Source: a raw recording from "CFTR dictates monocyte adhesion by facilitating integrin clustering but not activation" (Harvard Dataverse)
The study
The authors examine what the chloride channel CFTR, mutated in cystic fibrosis, does in monocyte adhesion and integrin behaviour. Flow-chamber recordings were made on three days, with or without the chemokine CCL2 and with 0, 10 or 50 µM CFTR inhibitor.

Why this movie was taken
It is one of several fields recorded for the condition without CCL2 (inferred from the folder label) and with 10 µM CFTR inhibitor (compound and timing not recorded). 'Rolling' names the assay, not what each cell does. Monocyte source is not recorded for this assay; other folders use human blood monocytes. The paper describes a chamber coated with P-selectin and ICAM-1. Greyscale is transmitted light with DIC-like relief; nothing is fluorescently labelled, so integrins cannot be seen. Dark bands at top and bottom appear to be the channel walls. Flow runs right to left (inferred); shear stress and time since flow began are unknown. 512 x 512 px, about 0.97 µm per pixel (inferred); 200 frames, 0.3 s apart, 0 to 59.7 s, every third raw frame, with fixed contrast and no registration. Cell density differs between fields, and one field cannot show an inhibitor effect.

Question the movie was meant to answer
How do monocytes move along or attach to the coated surface under flow in this condition?

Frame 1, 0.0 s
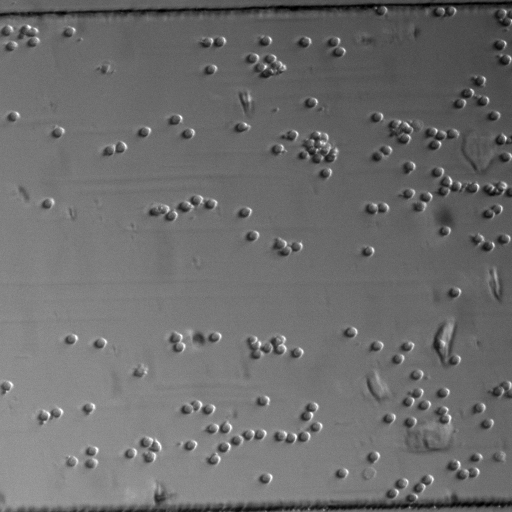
Monocytes leave the bloodstream by being caught on the vessel wall, and this chamber reduces that wall to two ligands. P-selectin on the surface binds PSGL-1 on monocyte microvilli through bonds that form and break quickly, so a cell pushed by flow can roll. ICAM-1 holds cells through β2 integrins such as LFA-1 and Mac-1, but firmly only once these are activated. CCL2 normally supplies an inside-out activating signal through CCR2; without it here, arrest would have to come from selectin engagement, basal integrin activity or some other stimulus. The inhibitor asks whether CFTR activity influences that balance, though one field cannot answer it.

At the start, well over a hundred cells already lie at the floor plane, singly, in short chains and in a few tight clusters. Nearly all are round, about 12 µm across and sharply focused, with no obvious spreading or polarised front, so most look captured but not crawling. The chains and clusters may reflect captured cells snagging later arrivals, or aggregates that arrived together. A few granular or faint, ghost-like cells are probably damaged. A still frame cannot separate slow rolling from firm arrest; displacement along the flow will.

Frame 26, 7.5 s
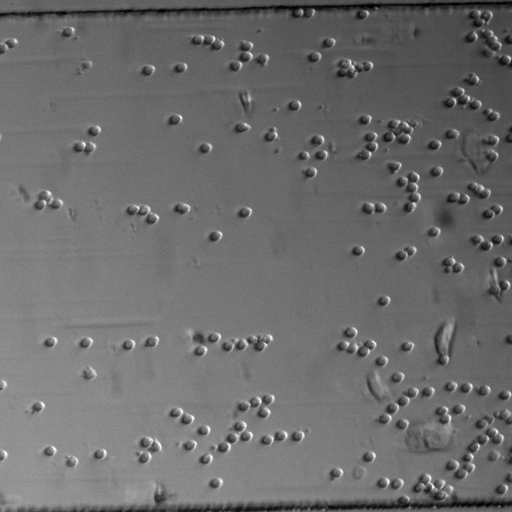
The captured monocytes are behaving as a mixed population, with stationary, slowly rolling and released cells side by side. Several single cells hold their place for the whole 7.5 s, so some arrest over this window occurs without added CCL2, whether through basal β2-integrin binding to ICAM-1 or dense selectin bonds. Others roll right to left, mostly at about 1-3 µm/s and a few at 6-9 µm/s, confirming the inferred flow direction and fitting P-selectin bonds that break upstream as new ones form. A granular cell rolls about 50 µm, slowing as it goes, so it is still adhesive despite probable damage.

Clusters are not equally secure: the largest is swept away within 1.2 s, leaving a few held singles and streaks of fast-moving cells downstream, while a smaller one near the upstream side stays put. Drag on the lost one probably exceeded its few floor bonds. Collisions matter too. A fast pair strikes a nearly stationary cell in mid-channel at 2.4 s and the three shift together; a fourth joins at 5.7 s, then all but the leading cell are gone by 6.3 s, leaving it held about 65 µm downstream of the first impact. Elsewhere, arrivals lodge beside held cells, lengthening chains in the upstream half, which supports snagging.

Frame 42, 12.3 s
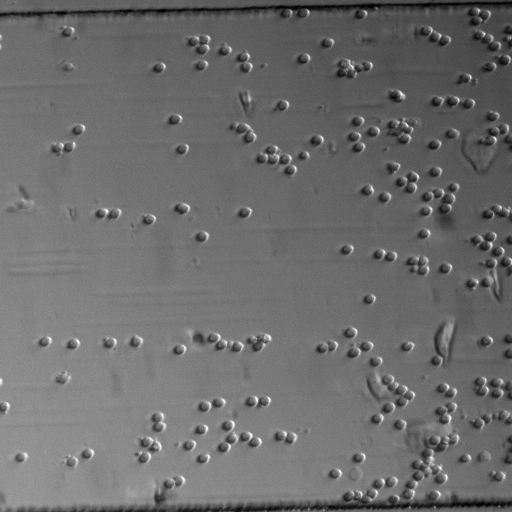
Rolling and arrest still coexist, and contact between cells now accompanies much of the sudden movement. Isolated rollers mostly make about 1-5 µm/s, a slightly wider range than before, while a large minority of single cells stay put, probably because bond number or integrin engagement differs from cell to cell. In mid-channel, fast-moving cells brush past a slow roller near 11 s without dislodging it. Elsewhere, the front two cells of a short chain jump about 20 µm by 10.2 s, just before extra cells reach the third, so bond failure or disturbed flow, rather than a push, probably freed them. They re-adhere at once and are still held when the arrivals have moved on by 11.7 s; the third barely moves throughout.

Near the lower wall upstream, strung-out cells pile into a compact group by 11.4 s, then spread over and around a flattened patch that may obstruct them. A four-cell group downstream loses three members, yet two other clusters hold fast, so anchorage must matter as well as drag.

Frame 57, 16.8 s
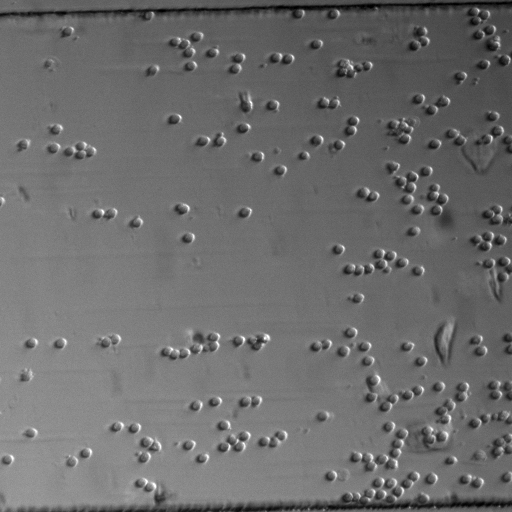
Releases and collisions now produce the largest displacements, although about half of the isolated cells simply go on rolling; most of the displaced cells are caught again, so their adhesion is reversible rather than lost. In the upper half of the channel, part of a five-cell cluster tears loose after 13.5 s and travels about 100 µm within roughly 0.6 s. It lodges against a stationary single cell, pauses, then shifts again, apparently taking that cell along, and the four stop behind another cell by 16.8 s. Two former cluster members stay behind as slow rollers. The once-stationary cell was therefore held by limited bonds, probably selectin or low-affinity integrin, not firm arrest.

Elsewhere, three fast cells pass a held chain at over 50 µm/s without scattering it, then brake to a few µm/s at its front, as expected if P-selectin bonds re-form quickly. Flattened material near the lower wall holds passing cells too, so some stopping there may be obstruction rather than ligand binding. Several isolated cells still have not moved.

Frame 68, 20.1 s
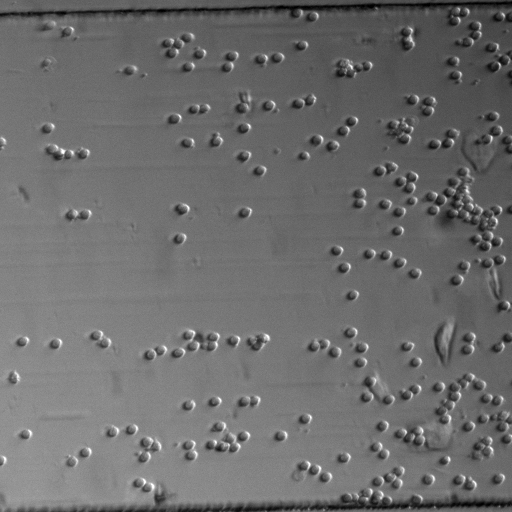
Grouped monocytes are being loaded, released and recaptured faster than the isolated cells around them move, so contact with neighbours still governs much of the traffic. In mid-channel, the front of a chain bunches into a compact group by 18.6 s; most of it is gone 0.3 s later, leaving two cells held and streaks well downstream. This looks like bond failure under shared drag, after which cells travel too fast for P-selectin to recatch them within that stretch.

Near the lower wall, several cells slide off the flattened patch between 18.9 and 19.5 s, then stop about 20 µm downstream beside a held cell. The patch therefore delayed them without fixing them. At the upstream edge, two dozen or so cells build into a dense band by 20.1 s, though whether they arrived already aggregated is unclear.

Isolated rollers still make about 1-6 µm/s, half of them below 2 µm/s, while several singles and two clusters stay put, consistent with stronger adhesion that imaging cannot assign to selectin or integrin.

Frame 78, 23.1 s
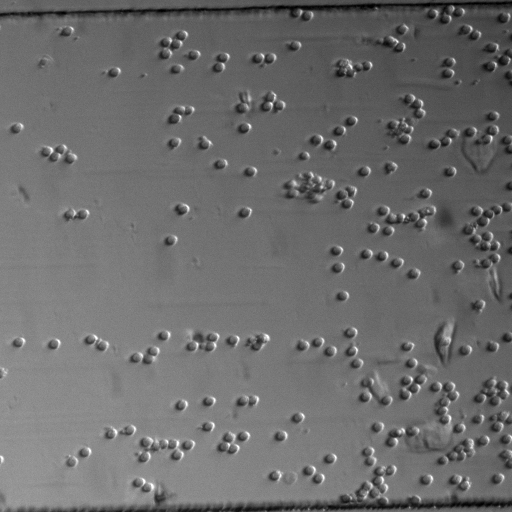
The dense upstream band is giving way in pieces, and the pieces keep their neighbours, so adhesion between monocytes can outlast their hold on the floor. From about 21 s its front tears off as a raft of roughly 15 cells that moves in surges: at about 20-35 µm/s at first, at 140 µm/s or more between 22.5 and 22.8 s, then at only 15-30 µm/s by 23.1 s just beyond a held trio. The slowing suggests that enough floor bonds, such as P-selectin bonds, can still re-form to brake it, or that contact with the trio does. Cell-cell contacts, possibly L-selectin with PSGL-1, probably hold it together, though shared debris could too. A second string follows more slowly; the rest stays upstream.

The raft sweeps up several slow rollers, yet one cell beside its path and the trio largely hold, so resistance varies from cell to cell. Elsewhere, a rolling pair stops against a nearly stationary cell, again supporting snagging, and another cell lodges on the spindle-shaped material, likely an obstruction. The fastest isolated roller reaches about 10 µm/s, while several singles and two clusters remain fixed.

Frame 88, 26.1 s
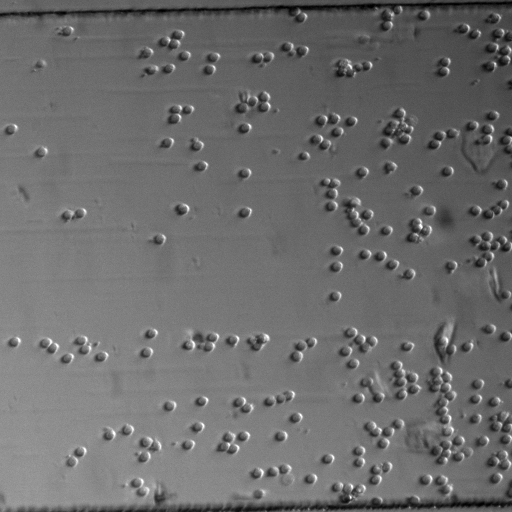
Rafting monocytes have outrun selectin capture, whereas smaller groups are still being recaptured. The raft leaves mid-channel by 23.7 s, when only fast streaks remain downstream. They pass close to a four-cell cluster that then sheds to one slow roller by 26.1 s; the raft may have weakened it, but direct contact isn't resolved.

By contrast, a three-cell string travelling at roughly 100 µm/s brakes near 24.0 s and creeps at about 3 µm/s for over a second, then jumps again. This fits P-selectin bonds that re-form quickly but remain few. Three other cells cross the spindle-shaped material, pause just beyond a single cell that stays put, then lodge against held cells farther on. A piece of the upstream band also tears away, and slows and compacts by 26.1 s, while the mid-channel chain ahead of it bunches and swings downstream.

Several singles and a compact four-cell group near the lower wall stay fixed without visible spreading, so longer-lived adhesion persists, through ligands the movie cannot identify.

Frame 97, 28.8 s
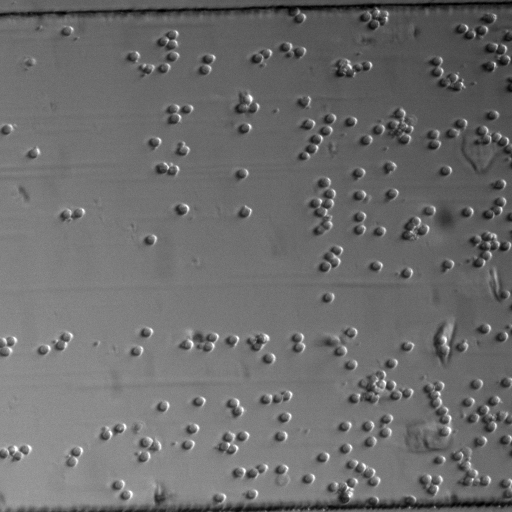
Obstacles and neighbours still decide where many monocytes stop, and each pile-up stores drag that is later released. Near the spindle-shaped material, several cells at one end of a chain tear off between 26.4 and 27.0 s, at roughly 40 µm/s. They run into the group ahead, and by 27.6 s the merged pile has slowed on the flattened material beyond. The rest of the chain stays anchored at its other end on the flattened patch, while most of the group beside it leaves within 0.3 s, so cells on the same obstacle are not equally held.

In mid-channel, cells of the bunched chain catch up with held cells and line up across the flow. Elsewhere, blurred, probably fast or lifted cells pass a six-cell group at 28.2 s, and three members are gone by 28.8 s.

Higher in the channel, a cell that had probably streaked past at over 100 µm/s brakes by 27.0 s and rolls at about 8 µm/s, with no cell touching it. Direct surface capture, as P-selectin would provide, therefore probably still works; several single cells and the four-cell group remain fixed.

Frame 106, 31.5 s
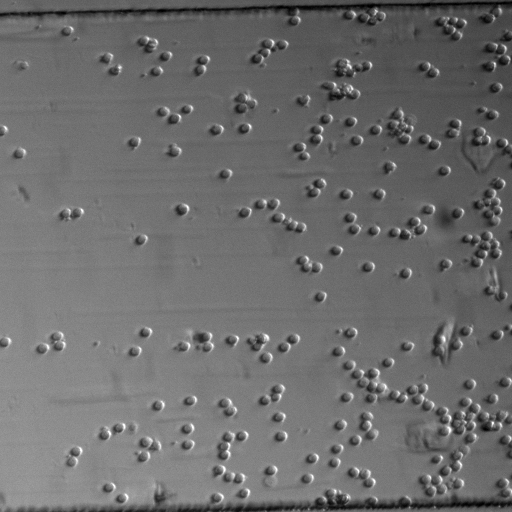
Adhesion strength differs even between touching monocytes, so groups now pivot and split around their best-held members. The chain on the flattened patch keeps one cell anchored while its free end swings downstream and meets the pile ahead, making a nearly continuous bridge that new arrivals extend upstream. That pile sheds several cells at its front. They linger until 30.9 s, then leave at roughly 200 µm/s, probably as their last floor bonds fail. In mid-channel, a four-cell group leaves its rear cell in place while the other three creep ahead about 17 µm.

Recapture still works. A cluster in the upper channel travels about 110 µm, mostly after 30.0 s, then brakes beside a held cluster that does not move. The bunched chain runs at about 30 µm/s and halts by 31.2 s, just short of a stationary cell without clear contact, so new P-selectin bonds are as likely as obstruction. Isolated rollers spread over about 1-7 µm/s, typically 2-3 µm/s, and several singles remain fixed and round.

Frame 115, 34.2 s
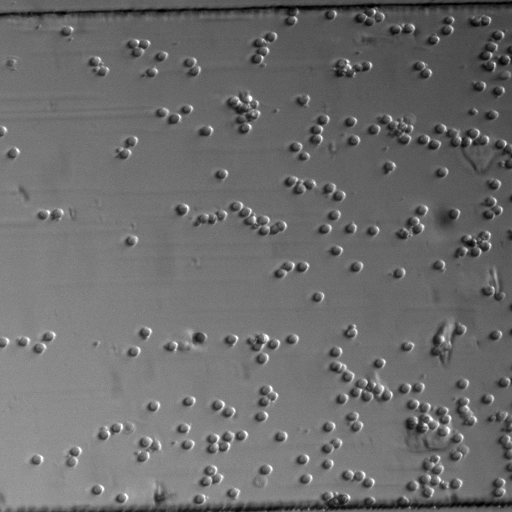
Held monocytes and flattened material are acting as local brakes: moving groups stop against them, while longer assemblies break where cells are weakly joined. In the upper channel, the cluster that had braked beside a held group lets go again, so that capture was temporary. It covers about 80 µm, mostly between 31.8 and 33.0 s, then compacts against another small cluster that hardly shifts. That cluster sits on a streak of flattened material, so obstruction and the cells' floor bonds may share the added drag; whether those bonds are P-selectin or integrin isn't visible.

Near the lower wall, the bridge parts by 32.4 s. Some linking cells join the downstream pile, while others stay upstream, so that cell-cell contact failed before their remaining floor adhesion. The dense group behind then slides onto the flattened patch, bunches by 33.6 s and fans out around it, consistent with obstruction.

In mid-channel, the front cells jump about 45 µm and stop short of a stationary single cell, again suggesting surface recapture. Isolated rollers make about 1-4 µm/s, and several round singles remain fixed.

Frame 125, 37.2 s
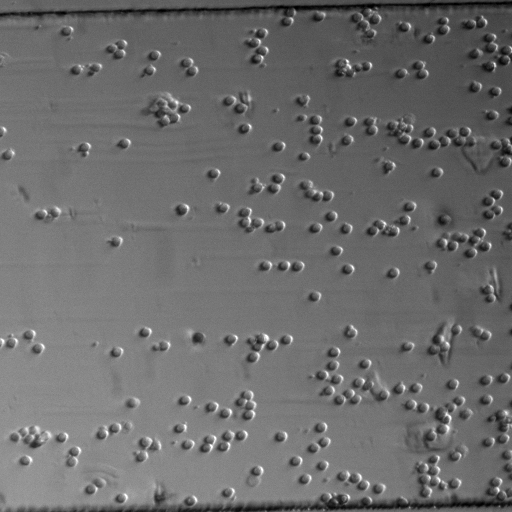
Adhesive strength now separates neighbours under the same push: weakly held groups ricochet downstream while some single monocytes withstand direct collision. In mid-channel, the four front cells close on the stationary cell they had stopped short of, crowd around it by 34.8 s, then streak away by 35.7 s without dislodging it. That cell must carry many or long-lived bonds, possibly basal integrin bonds to ICAM-1.

Near the lower wall, a compact group of about seven cells leaves the flattened patch after 35.1 s at roughly 200 µm/s. It slows around 36.3 s beside a held trio that barely moves, then breaks away again and is nearly at the downstream edge by 37.2 s.

The upper cluster also tears loose, gathers three cells ahead and slows from about 45 to 15 µm/s, as P-selectin recapture or added anchorage would allow. It leaves two or three cells beside the streak of flattened material, in keeping with obstruction there. Isolated rollers continue at about 1-7 µm/s, most near 2 µm/s.

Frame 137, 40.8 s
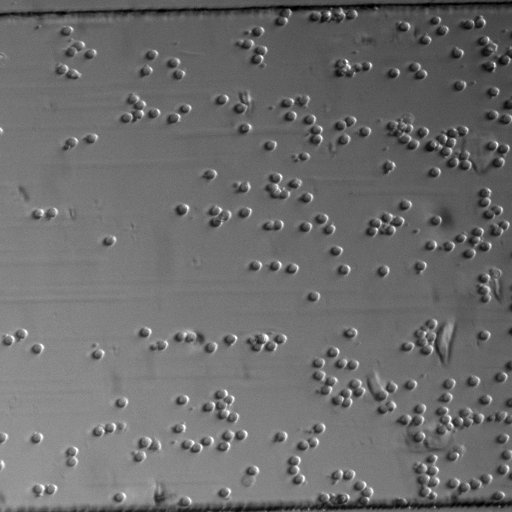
Obstacles now mostly delay monocytes, while the best-held cells set where they gather next. Several monocytes pile onto the spindle-shaped material as a pair arrives from upstream. By 40.2 s they are slipping past it, and by 40.8 s about six lie clear of it, against the single cell downstream, which has not moved. This supports obstruction rather than ligand binding at the spindle, and strong floor attachment in the single cell.

The upper cluster splits: its front streaks away by 38.4 s, its rearmost cell holds, and most cells between string out at roughly 8 µm/s. They probably keep enough P-selectin bonds to roll once the shared drag falls. In the lower channel, four grouped cells advance about 25 µm, mostly before 39.0 s, then lodge beside two slow cells that barely shift.

Isolated rollers range from under 1 to about 9 µm/s, most near 2 µm/s. Several singles remain round and fixed, so lasting adhesion still occurs without visible spreading.

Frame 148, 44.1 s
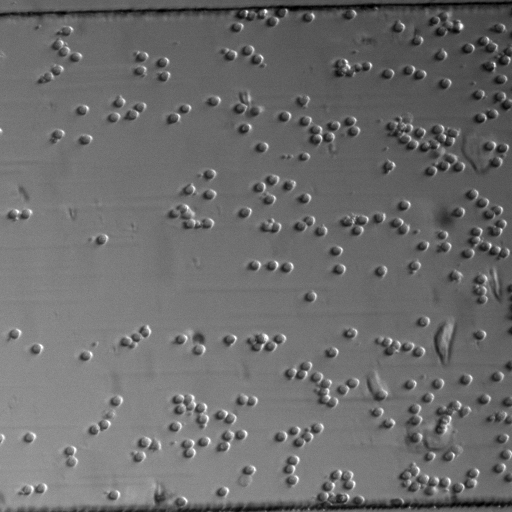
The best-held monocytes now act as anchors that let neighbours pile up and leave without being pulled along. Just downstream of the spindle-shaped material, the six cells resting against the stationary single cell close into two columns by 43.5 s. Four then tear away, stringing out about 25 µm ahead by 44.1 s, while two others and the anchor stay. Bonds therefore failed in part of the group only, and the anchor's hold on the floor survived both the load and its release.

The next group downstream behaves similarly: two cells run about 30-40 µm past a fixed neighbour between 42.9 and 43.5 s, then slow against the front cell, which has itself advanced. In mid-channel a compact cluster loosens into a line, probably through uneven floor adhesion. Cells also bunch along the flattened patch, again suggesting obstruction.

Isolated rollers make about 1-7 µm/s, consistent with P-selectin bond turnover; several singles and two clusters remain fixed, and the singles are still round.

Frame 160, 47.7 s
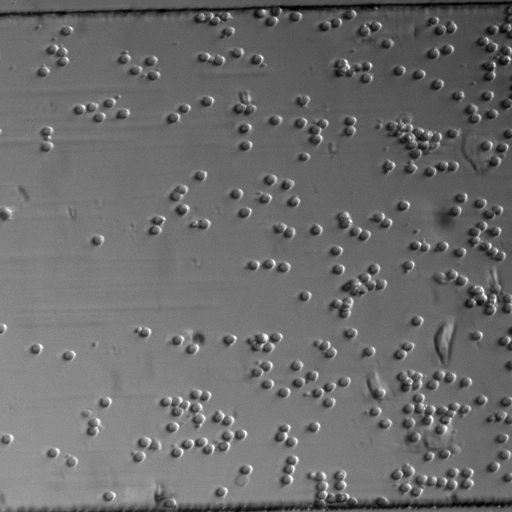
Weakly anchored groups are again stopping on material at the upstream edge and then failing together, while cells they brush keep their grip. A dense group reaches the paired streaks of flattened material by 45.9 s. Part of it tears away by 46.5 s in two sections, leaving roughly nine cells behind, so obstruction again holds only some of them. The leading string then slows and bunches as the compact section runs up at about 100 µm/s. A slow roller that the string passed has moved only about 6 µm in 3.6 s, so its floor bonds, possibly P-selectin, outlasted the contact.

Just downstream of the spindle, the anchor still holds as another cell swings around it. Cells shed earlier stop at a neighbour downstream. Farther downstream, fast cells reach a roller near 46 s and are gone by 47.1 s without taking it along. Another group slows and compacts above the flattened patch. Isolated rollers make about 1-4 µm/s, and several round singles remain fixed.

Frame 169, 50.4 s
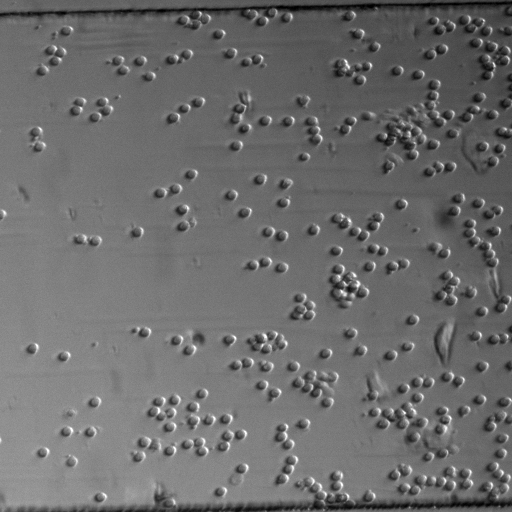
The monocytes are passing load from group to group, with slow single cells as the firmest stopping points. The cells left at the paired streaks slide clear by about 49.5 s, so that obstruction only delayed them. The group strings out, and its front cells tear off after 49.8 s; some probably join the mid-channel cluster, which packs tighter by 50.4 s. Just ahead, a four-cell group creeps, then jumps about 17 µm and stops against a slow roller that has advanced only 5 µm in 2.7 s, so that cell's floor bonds are bearing the contact.

Near the lower wall, a compact cluster creeps up to flattened material, slips past after 49.5 s at roughly 80-100 µm/s and runs into the next group. In the upper channel, a dense arriving group accelerates into a held cluster. Blurred cells, probably moving fast or lifted, skirt its edge, while the cluster has shifted about 15 µm without breaking up.

Isolated rollers make about 1-4 µm/s, as P-selectin bond turnover would allow, and several round singles remain fixed.

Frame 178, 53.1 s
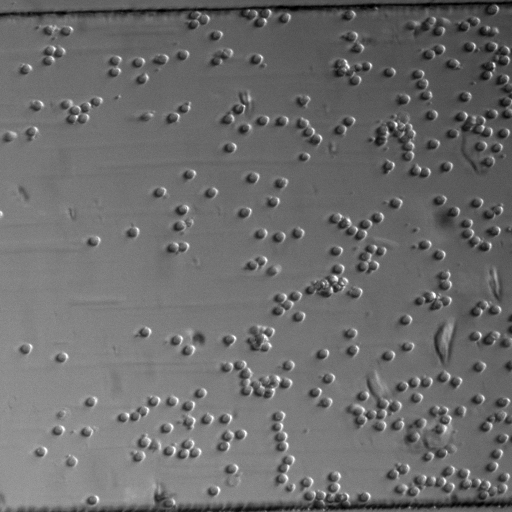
The cluster loaded at the end of the last interval has now failed in part, and the monocytes in its path show how unevenly floor adhesion is distributed. In the upper channel, several cells tear away by 51.0 s and travel at roughly 170 µm/s, too fast for lasting P-selectin recapture. They run over or past a line of held cells, bunch briefly at the flattened material there by 51.6 s, and are gone by 52.2 s. Most of the line has moved no more than about 10 µm, while an arc of cells remains at the original cluster.

In the lower channel, the released cluster covers about 35 µm by 51.0 s, then slows to around 7 µm/s as it joins cells ahead, so neighbours or re-forming bonds can still brake it. The mid-channel cluster stretches toward the four-cell group, which creeps onward.

Isolated rollers make about 1-2 µm/s, occasionally more, and several round singles remain fixed, still without visible spreading.

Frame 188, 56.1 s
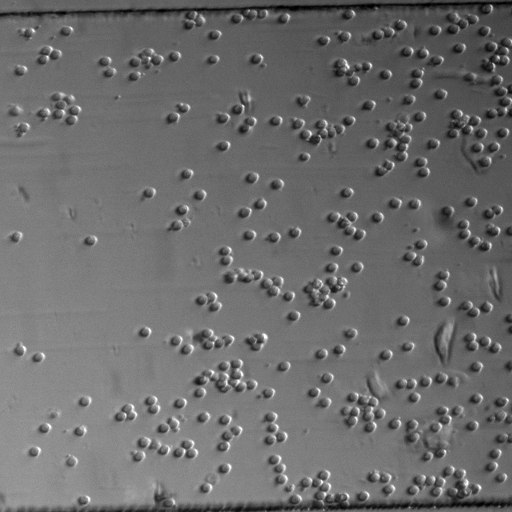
The monocytes are again sorting by floor adhesion, with drag-loaded groups failing around better-held cells and some caught just beyond them. In mid-channel, three of the four-cell group jump about 40 µm within 0.3 s, by 53.4 s, and slow to around 12 µm/s, while their rear cell creeps only 6 µm in 3 s. The cluster behind stretches to that rear cell, and its leading cells gather there. A small group lodges against the cluster until about 54.9 s, tears off at roughly 175 µm/s by 55.5 s, and brakes just past those cells, through contact or re-formed bonds.

In the lower channel, a compact cluster sheds several cells onto held neighbours, while about four barely move. In the upper channel, cells leave the arc and bunch on the held line.

One isolated cell probably lets go after 54.3 s, travels about 110 µm and slows without touching another, consistent with P-selectin recapture. Isolated rollers make about 1-7 µm/s, most near 2 µm/s; several round singles remain fixed.

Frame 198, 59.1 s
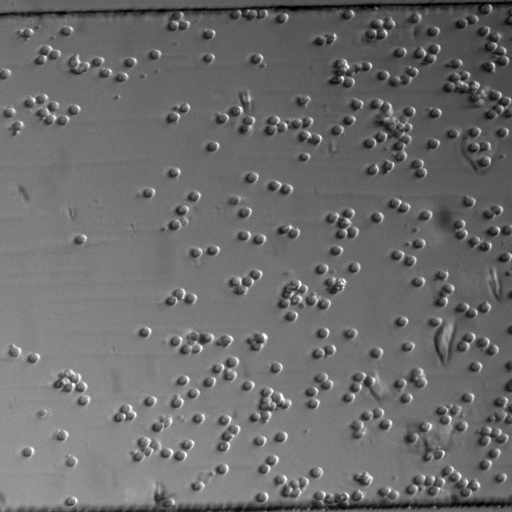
The monocytes end as they began, with group adhesion failing and re-forming around better-held cells. The small mid-channel group that had braked at 56.1 s is gone by 56.7 s, so that capture was only momentary. In the lower channel, about seven cells tear from a cluster at roughly 80 µm/s, leaving a trio creeping about 5 µm. They slow to around 15 µm/s near a round single that stays fixed, so re-formed P-selectin bonds probably contribute.

Most of the cluster beside the flattened material lets go between 57.0 and 57.6 s. Several cells brake against a nearly stationary monocyte by 58.5 s, while new arrivals refill the vacated site, again pointing to obstruction there. An upper cluster advances and loosens into a string.

Isolated rollers make about 1-6 µm/s, most near 2 µm/s, and several singles and a compact four-cell group stay fixed. Rolling, recapture and lasting adhesion without visible spreading thus coexist here; integrin state and any CFTR effect cannot be read from this field.

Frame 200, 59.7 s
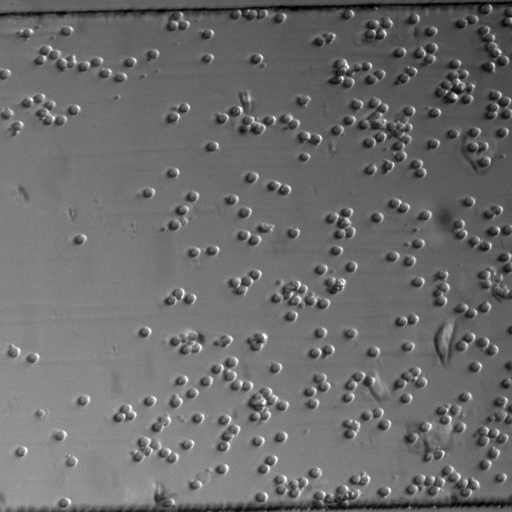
Recapture of the monocytes remains provisional right to the end of the recording. In the lower channel, the seven or so cells that had slowed near the fixed single are gone by 59.4 s, with streaks near the downstream edge, so any re-formed P-selectin bonds I inferred there were too few to hold a compact, high-drag group. The round single has not moved.

Other cells are still running into held neighbours. Just downstream of the spindle, one travels at a steady 35 µm/s or so until it reaches an almost motionless cell at 59.7 s, too late to see whether it is held. In the upper channel, several cells advance about 15-20 µm and lodge against a held pair, while farther upstream a loose group packs together. In mid-channel, a granular cell leaves its partner at roughly 30 µm/s; the partner stays, so even touching neighbours differ in floor adhesion. A new group reaches the upstream flattened streaks by 59.7 s, also too late to tell whether it stops. Isolated rollers make about 1-12 µm/s, and several singles stay fixed and round.

